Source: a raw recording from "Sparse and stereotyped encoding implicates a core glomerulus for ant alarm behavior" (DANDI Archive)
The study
The authors image odour-evoked calcium signals in the antennal lobe, the brain's first smell centre, of living clonal raider ants (Ooceraea biroi). They ask how alarm pheromones are represented across its glomeruli, and how alike this is between individuals.

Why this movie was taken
It is one of many recordings, from the unilateral alarm pheromone set; others use other pheromones, general odorants or paraffin oil (negative control). A worker 92-99 days into adulthood received 12% 6-methyl-5-hepten-2-one from 2.3 to 7.3 s. GCaMP6s, driven by ObirOrco-QF2 in olfactory sensory neurons, brightens as calcium rises in their axons. Right antennal lobe, up lateral, right anterior (the picture may be rotated or mirrored). Two-photon, 40 volumes about 1.2 s apart, 0 to 47.18 s; 0.385 µm per pixel, each panel about 148 µm wide. Left: fluorescence, maximum projection of 8 of 33 planes (35-140 µm deep, 15 µm apart), dim planes brightened. Right: largest dF/F among planes against the first two volumes, black 0% or less to white +181%; falls are not shown. Depth is lost and tissue between planes missed. Sideways shifts were corrected; depth drift and bleaching were not, and movement can cause speckle, patches or bright edges at right.

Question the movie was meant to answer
Does calcium in the antennal lobe change around this odour's delivery, and if so where, when and for how long?

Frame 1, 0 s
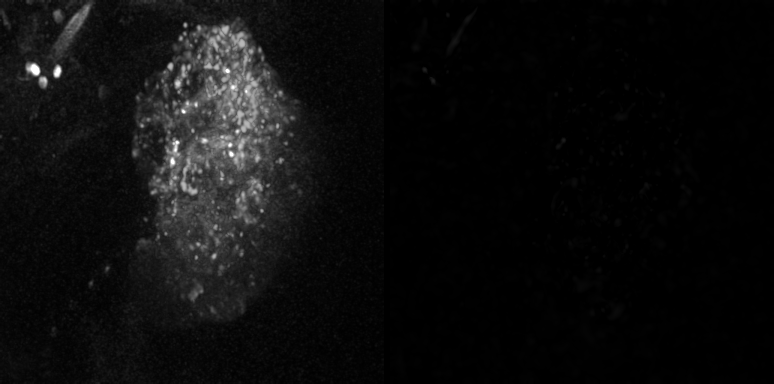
The olfactory sensory neurons of this living ant are at rest, with clean air presumably still reaching the antenna and the ketone not due until 2.3 s. Their cell bodies lie in the antenna, and GCaMP6s here reports calcium in the axons they send into the antennal lobe. Those axons fill an elongated lobe with dense bright puncta, probably varicosities and axon bundles, so resting brightness reflects how much sensor and axon is present as well as calcium.

In insects generally, neurons expressing the same odorant receptor converge on shared glomeruli, of which this ant has about 500. There they synapse onto projection neurons and local interneurons, which are unlabelled here. When an odorant opens receptor–Orco channels, spikes reach the terminals, and calcium enters to drive transmitter release. 6-Methyl-5-hepten-2-one is an alarm compound in several ants; the experiment asks whether it recruits a few glomeruli or many.

The dF/F map is almost empty, but this volume helps define its own baseline, so that shows little difference between the first two volumes rather than silent axons. The very bright round bodies outside the lobe could be other GCaMP-expressing cells or autofluorescent tissue; this frame cannot tell which.

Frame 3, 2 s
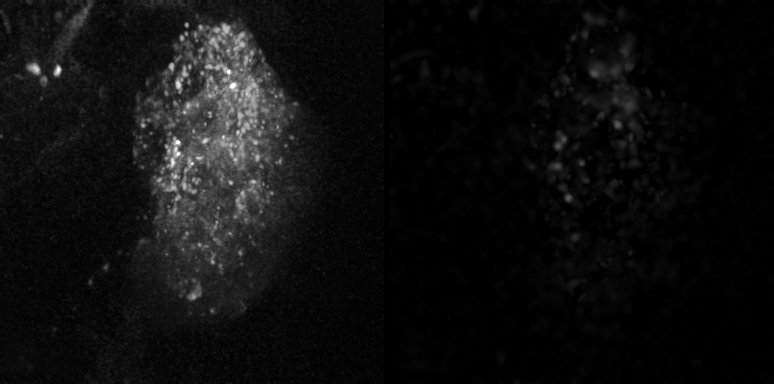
The brain appears to have shifted in depth just as odour delivery began, so any first calcium response is mixed with movement. This volume starts at about 2.4 s, barely after 2.3 s. Across the lobe some bright puncta have vanished while others appear, and the round bodies and fibre outside it have dimmed together, although the lobe's outline has hardly moved. Tissue sliding between the widely spaced planes explains that better than separate cells changing calcium at once; a movement of the ant is a likely cause.

The dF/F map, nearly empty one volume earlier, now has weak rises. The small spots along the posterior side are suspect, because a shifted bright punctum would look the same. The broader, smoother patches toward the lateral end are roughly glomerulus-sized and could be sensory axons beginning to take in calcium as the ketone reaches the antenna. If they are, they should strengthen while odour flows and fade after it stops.

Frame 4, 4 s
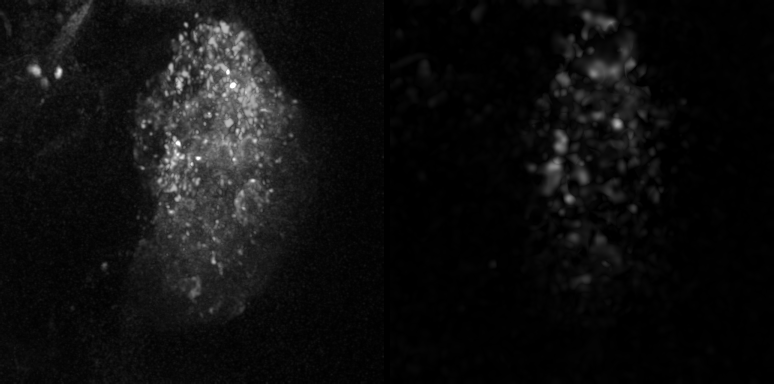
The brain has shifted farther about 1.3 s into the odour, and this movement, rather than calcium entering axons, probably explains most of the rises now spread over the lobe. Near the lateral end, the smooth patch with two brighter cores has roughly doubled, but so have the posterior spots and many small spots elsewhere. Sensory axon groups with different receptors would not be expected to gain calcium in such close step. In a recording of this same ant given 4-methyl-3-hexanol, the lateral place also brightened as the lobe shifted, so it is a poor sign of a response to the ketone. The fainter patch just medial to it has weakened while odour should still be flowing, so my earlier grouping of both as possible responses was too generous.

Along the posterior side, one of the brightened spots now extends into a broader smear. This could be terminals taking in calcium, but fluorescence there is crowded with bright puncta, where a depth shift easily mimics a rise.

The fine speckle now spread through the lobe is probably mostly movement too: puncta have again changed, and a ring-like outline, perhaps a glomerulus border, has become clearer anteriorly. It therefore does not show broad recruitment.

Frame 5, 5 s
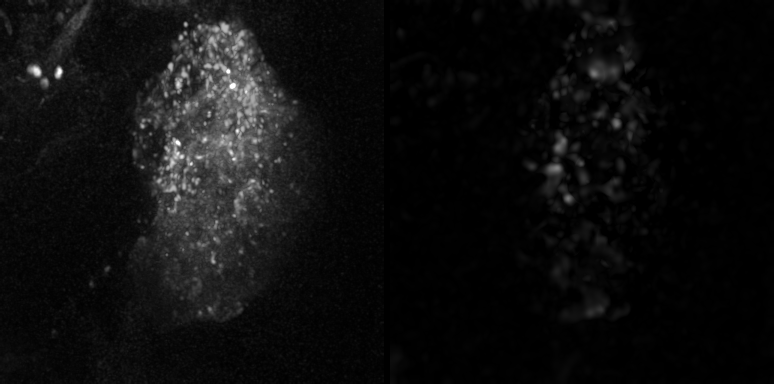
The lobe's signals fall back together about 2.5 s into the odour, so none yet behaves like sensory axons that keep firing while the ketone flows. The lateral patch and most posterior spots lose roughly a third to two-fifths of their dF/F in this one volume, and the puncta partly regain their starting arrangement. Many axon groups clearing calcium at once during continuing odour is unlikely; the brain sliding part of the way back toward its baseline depth explains it better.

The lateral patch, the posterior spots and one within the lobe stay in the same places as they weaken. That makes random flicker unlikely, but tissue held at a smaller depth offset would look just like this.

The movement is not a simple return: puncta near the medial end have faded and a new smear lies along the medial edge, probably displaced tissue rather than a newly recruited glomerulus. No glomerulus-sized rise yet stands apart from the movement, so an early calcium response is either weak, hidden or not yet under way.

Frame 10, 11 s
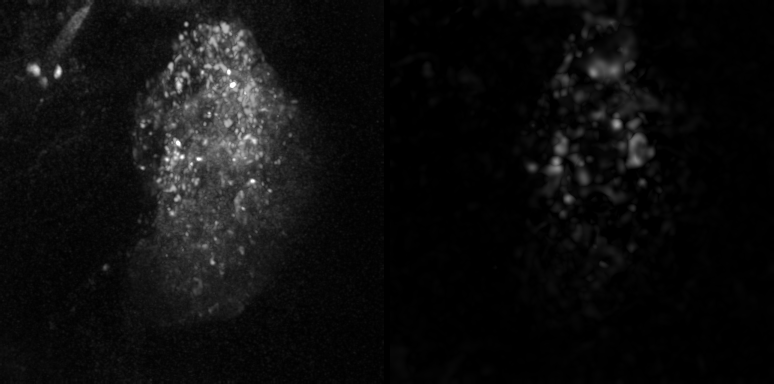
One group of sensory axons on the anterior side of the lobe now appears to be loading with calcium, a late but much better candidate for an odour response. Its mean dF/F is under +10% as odour ends, about +20% over the next two volumes and +41% by 11 s, in a compact, roughly glomerulus-sized shape about 13 µm across with a brighter rim, and the raw fluorescence there brightens too. It kept rising at 10 s while many other signals weakened, which movement of the whole brain does not easily explain. In another recording of this ant given the same ketone, a patch of the same shape rose in the same place, and two other ants also gained a glomerulus-sized anterior patch, so a chance local displacement is now less likely. Odour lingering around the antenna, slow calcium accumulation or an off-response could account for the delay; in flies, some sensory axons do respond after the odour ends or outlast it (PMC5960692).

The lateral patch nearly vanished during the odour, returned after it, faded and returned again. The posterior spots and the medial-edge smear also came and went, so the brain is probably rocking in depth. If the anterior rise is calcium, it should persist through these swings.

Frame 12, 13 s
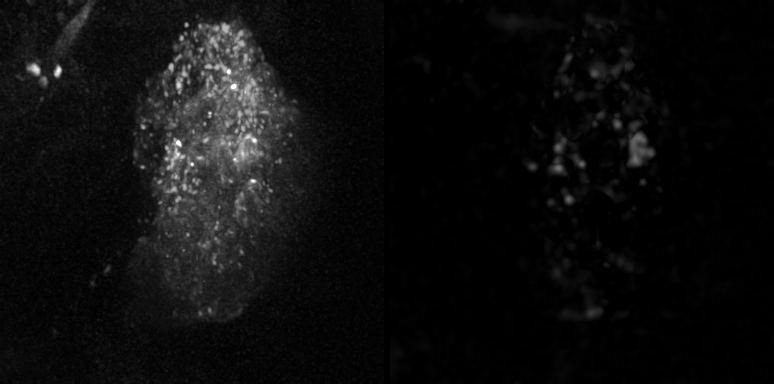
The anterior group of sensory axons still appears to be holding raised calcium 6 s after the odour ended, and this remains the strongest candidate response. Its compact dF/F patch keeps its place and strength at 12 and 13 s, while its dim centre fills in and the raw fluorescence there goes on brightening slightly. GCaMP6s decays slowly, but a plateau this long without visible decline would probably need continuing calcium entry, perhaps because ketone lingers at the antenna or the axons keep firing.

The lateral patch loses more than half its signal within one volume and only one core stays visible. That is too abrupt for ordinary GCaMP6s clearance and fits movement better. By 13 s the brain has slid part of the way back toward its baseline depth: most posterior spots lose about half their strength together, the fibre outside the lobe dims, and weak rises appear along the medial edge and outside the lobe. The anterior patch survives this shift with almost no loss, as expected of axons that really hold more calcium, although a local depth offset is not excluded.

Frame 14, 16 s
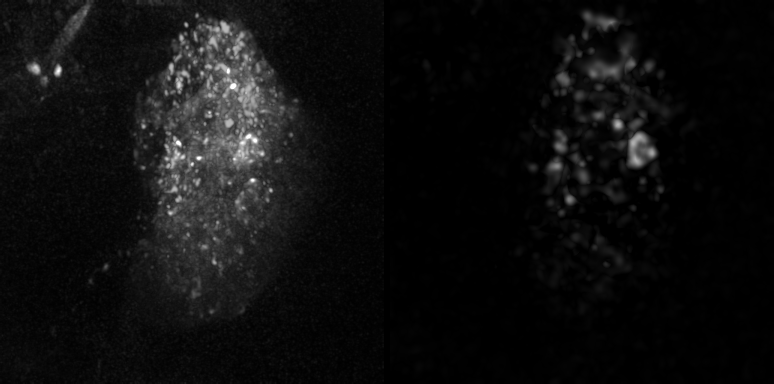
The anterior group of sensory axons still appears calcium-loaded more than 8 s after the odour ended, and this interval gives the best evidence yet that the rise is not only movement. At about 15 s the posterior spots and much of the fine speckle fade, and the puncta come back close to their starting arrangement, suggesting that the tissue has returned nearer its baseline depth. Yet the anterior patch stays fully strong, at about +47%. A whole-brain offset should have weakened it too; a local distortion remains possible.

By 16 s the brain has shifted again: puncta change across the lobe, the medial border dims, and speckle and edge signals return. The anterior patch brightens in this same volume, to about +70% with a clearer rim, so part of that extra gain may be displacement rather than new calcium entry.

The lateral patch shows the contrast. Only one of its cores is partly visible in the quiet volume while the other fades, and both jump back when the brain shifts at 16 s. It follows the movement and gives no support for a second group of responding axons.

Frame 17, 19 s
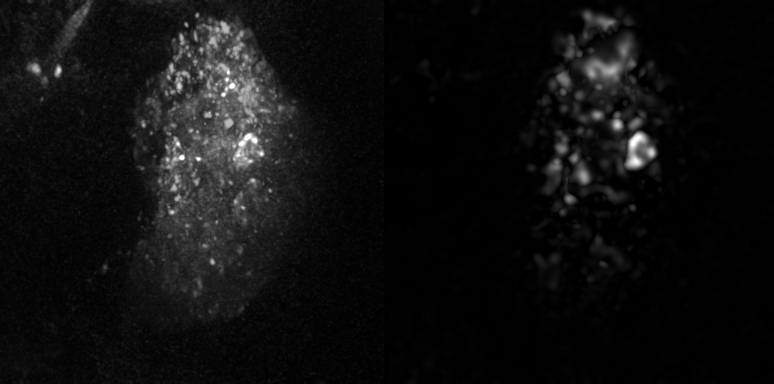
The anterior group of sensory axons reaches its strongest signal so far about 12 s after the odour ended, having climbed in every volume of this interval. Its mean dF/F goes from about +77% at 17 s to +89% and then +103% at 19 s, with the bright rim intensifying around a dim core and the raw fluorescence rising in step. Such slow growth is odd for a 5 s odour pulse, but in the other recording of this ant given the same ketone, the same place also kept strengthening long after the odour. Slow growth is therefore probably part of this response rather than evidence against one; lingering ketone or firing that builds up could cause it. In honeybees, branches of sensory axons lie mainly in a glomerulus's outer region (PMC4148592), so a rim could mark real terminals, but a displaced border would look similar.

The two-cored lateral patch, a spot just inside the posterior side and a faint band within the lobe behave differently: they brighten mainly in one step at 18 s, as the puncta move farther from their starting arrangement. One shared depth shift explains this better than separate axon groups all gaining calcium at once, and it could be adding to the anterior gain as well.

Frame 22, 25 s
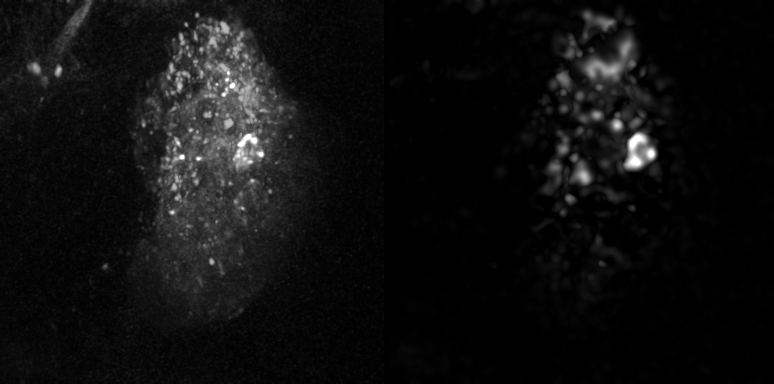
The anterior group of sensory axons gains further and reaches about +128% mean dF/F, with no decay 18 s after the odour ended. Its rim is now nearly saturated in dF/F, one spot on its anterior edge has brightened, and the matching raw puncta have grown brighter too. GCaMP6s would be expected to clear within seconds once firing stopped, so a real calcium rise would need continued entry, from lingering ketone, persistent firing or perhaps terminals that cannot restore their calcium balance; in fly sensory neurons that restoration depends on a sodium–calcium exchanger (PMC6038709).

The spot just inside the posterior side brightens at 22 s, falls at 24 s and partly recovers, and the lateral patch dims in that same 24 s volume. The anterior patch holds through it, so a single shared shift does not explain all of its signal. The stable spatial pattern elsewhere suggests the brain has settled at an offset depth. A slow local drift could still add to the anterior rise, but two other ants given this ketone also held a compact anterior patch for tens of seconds, which favours a long-lasting sensory response.

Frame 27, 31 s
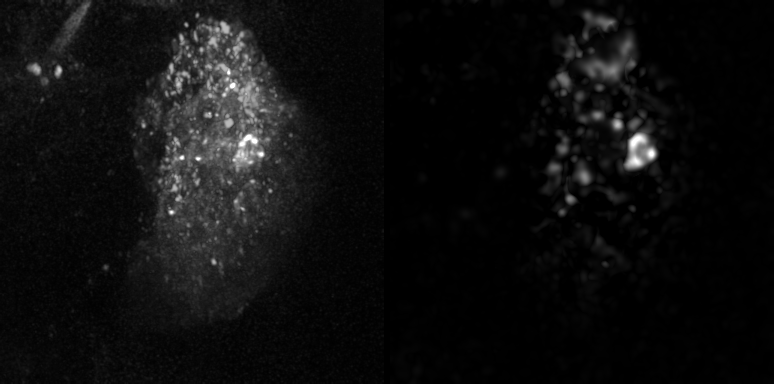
The anterior group of sensory axons keeps its raised signal 24 s after the odour ended, but it has stopped growing. Its rim loses a little brightness, mainly on its posterior-medial side, while the spot on its anterior edge stays bright. That loss is scarcely larger than the flicker between volumes, so it is not a decay of the kind expected if calcium were being cleared.

The lateral patch fades unevenly by about a third, mostly in the first volume, and the spot just inside the posterior side weakens too, recovering briefly at 30 s. The other spots keep their places, so the brain has probably stayed near the same offset depth. Slight drift or bleaching explains this flickering loss better than slow calcium clearance.

A fixed pattern of weak rises this long after the odour favours a lasting displacement over many axon groups firing in parallel. The anterior patch, far stronger and able to hold through earlier movements that dimmed the rest, is the one place where persistent calcium entry is the better reading.

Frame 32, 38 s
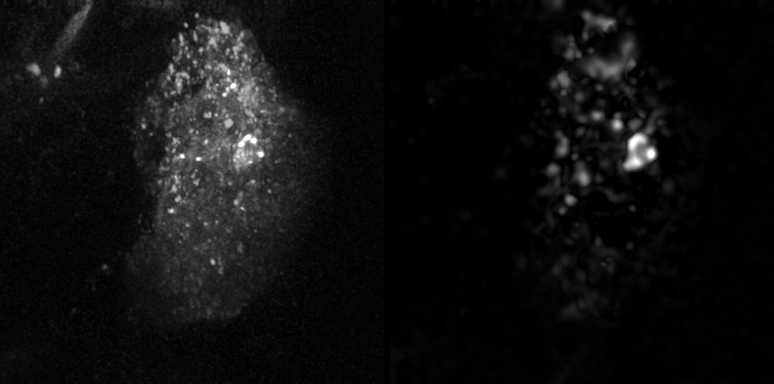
The anterior group of sensory axons still shows no calcium clearance about 30 s after the odour ended. Its patch dips slightly at 33 s, recovers by 34 s and is at least as bright by 38 s, especially at the spot on its anterior edge. The small rim loss I noted earlier was therefore not the start of a decay.

The dip at 33 s coincides with dimming of the lateral patch and a weak rise along the medial edge, and all three reverse one volume later, as a brief movement of the brain would produce. The lateral patch then stays close to its 31 s level, which weakens slow calcium clearance further as the reason for its earlier fading.

From 35 s a faint curved streak appears just lateral to the anterior patch and persists. It could be an axon bundle, but with speckle spreading and the medial-edge rise back at 38 s, slow displacement is likelier than newly recruited axons. Persistent calcium remains the better reading for the anterior terminals alone, although this recording by itself cannot prove it.

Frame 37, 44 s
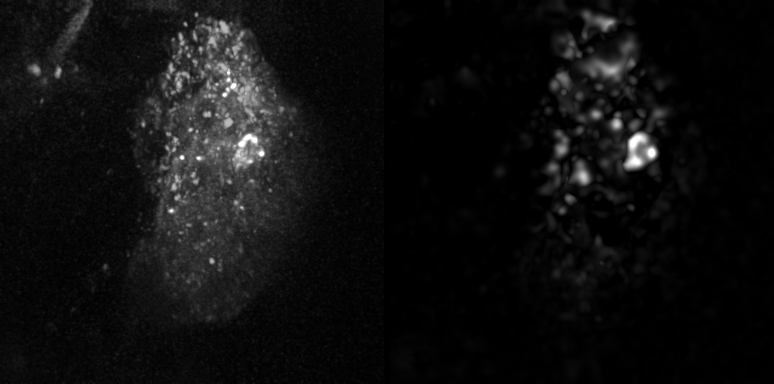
The anterior group of sensory axons still shows no calcium clearance about 36 s after the odour ended. Its bright rim, dim core and anterior-edge spot stay essentially unchanged from 38 to 44 s, and the matching raw fluorescence stays bright. If this is calcium, entry must be balancing extrusion, perhaps through persistent firing or failed calcium regulation. A lasting local displacement would also hold such a fixed pattern, but would not by itself explain why a compact anterior patch also stayed raised in two other ants given this ketone.

The weak medial-edge rise disappears by 40 s, returns at 41 s and fades again, so calling it slow displacement at 38 s was wrong; brief rocking of the brain is likelier. The anterior patch barely follows these changes, so that small movement is not what sustains it.

The spot just inside the posterior side gains modestly by 41 s and keeps it, while the lateral patch also persists. Neither tracks odour delivery, so they add no evidence for further axon groups responding to the ketone.

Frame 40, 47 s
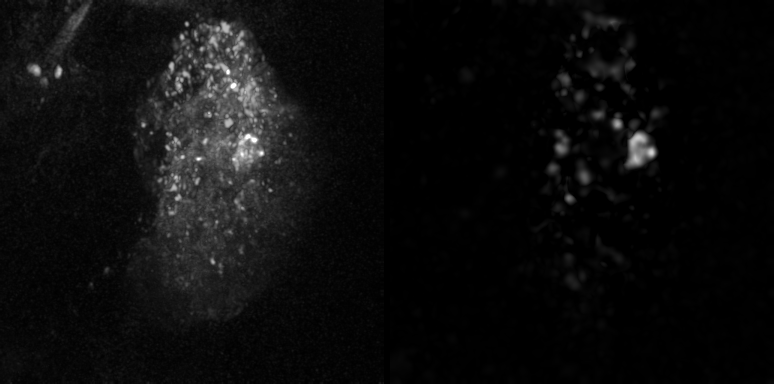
The anterior group of sensory axons ends the recording still raised, though its dF/F now drops with a movement of the brain. It stays high to 46 s with only slight dimming, then falls within one volume from about +110% to +84%: the rim and anterior-edge spot weaken while the core stays filled. The lateral patch nearly vanishes and the spot just inside the posterior side fades in that same volume, as the round bodies outside the lobe, which dimmed in the first shift at 2 s, brighten again. The brain has therefore probably moved part of the way back toward its baseline depth. Such a shared fall is too abrupt for calcium clearance, so my 44 s view that movement barely affects the anterior patch holds only for small rocking.

The raw fluorescence of these axons falls by only about 6% and remains over a third above its starting level, nearly 40 s after the odour. In the other recording of this ant, the dF/F of the same place also swung with movement while its raw fluorescence stayed high. Most of the rise is therefore probably calcium, with a contribution from position. The movie shows one late, long-lasting response in a glomerulus-sized region, fitting the sparse code reported for other alarm compounds in this species (PMC11265976), while movement could hide weaker or earlier ones.

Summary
Olfactory sensory neurons in the antenna send axons into the antennal lobe. There, in insects generally, axons sharing a receptor converge on glomeruli, and spikes open calcium channels in their terminals. GCaMP6s reports that calcium, but here depth movement is mixed in.

At 0 s the axons showed only their resting pattern of bright puncta. At about 2.4 s, just as the ketone began, the brain probably shifted in depth: puncta changed across the lobe and structures outside it dimmed. Lateral and posterior rises followed, but they rose and fell together with the movement rather than with the odour. A compact anterior patch, about 13 µm across and so roughly glomerulus-sized, was faint as odour ended near 7 s, reached about +41% by 11 s, climbed to a maximum near +128% at 25 s, and stayed high to 46 s. It held through a return toward baseline depth at 15 s. At 47 s it fell abruptly with the lateral patch, probably as the brain moved back, yet most of the rise remained. Persistent calcium in one axon group is the best explanation; displacement probably adds to its size.

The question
The movie answers this mostly yes, for one place. Calcium probably rises in one anterior, glomerulus-sized region: absent at 0 s, not evident at 5 s, clear at 11 and 16 s, near its strongest at 25–44 s, and reduced but present at 47 s. It emerges around odour offset and outlasts it by almost 40 s. A second recording of this ant with the same ketone shows a patch of the same shape at the same place, also growing long after the odour, and two other ants show a sustained anterior patch. In this ant given 4-methyl-3-hexanol, despite comparable movement, that place rose far less, although it started brighter. The 2 s shift still hides whether anything begins at onset. Broad recruitment is not supported, which fits the few glomeruli reported to answer other alarm compounds in this species (PMC11265976), although weak responses or responses between planes could be missed. No paraffin-oil recording was compared, so an effect of the air pulse itself is not excluded.

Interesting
1. The anterior rise grows for about 18 s after the odour and shows no smooth decay. It could mean prolonged firing, lingering ketone or slow calcium removal in one axon group. I am fairly confident that it is a response, and not confident of the cause. Shorter pulses, a measured odour trace at the antenna and recordings of spikes would separate these; paraffin oil and a calcium-insensitive red marker would test movement.

2. That patch has a bright rim and dim core in most volumes, but the core is nearly as bright as the rim at 13–15 s and fuller at 47 s, when the brain lies nearer its baseline depth. Sensory terminals may be concentrated in the glomerulus's outer region, as in honeybees (PMC4148592), with the ring depending on which depth is sampled; confidence is moderate for the pattern and low for its cause. Fine-step imaging, or synaptic and axonal staining of the same lobe, would test it.

3. The lateral lobe holds dense, bright puncta, whereas the medial part is dimmer and more diffuse throughout. Axon density, sensor expression or glomerular type could differ, but depth and scattering could also cause this; confidence is low to moderate. Cleared-tissue imaging of GCaMP with a neuropil stain would distinguish them.

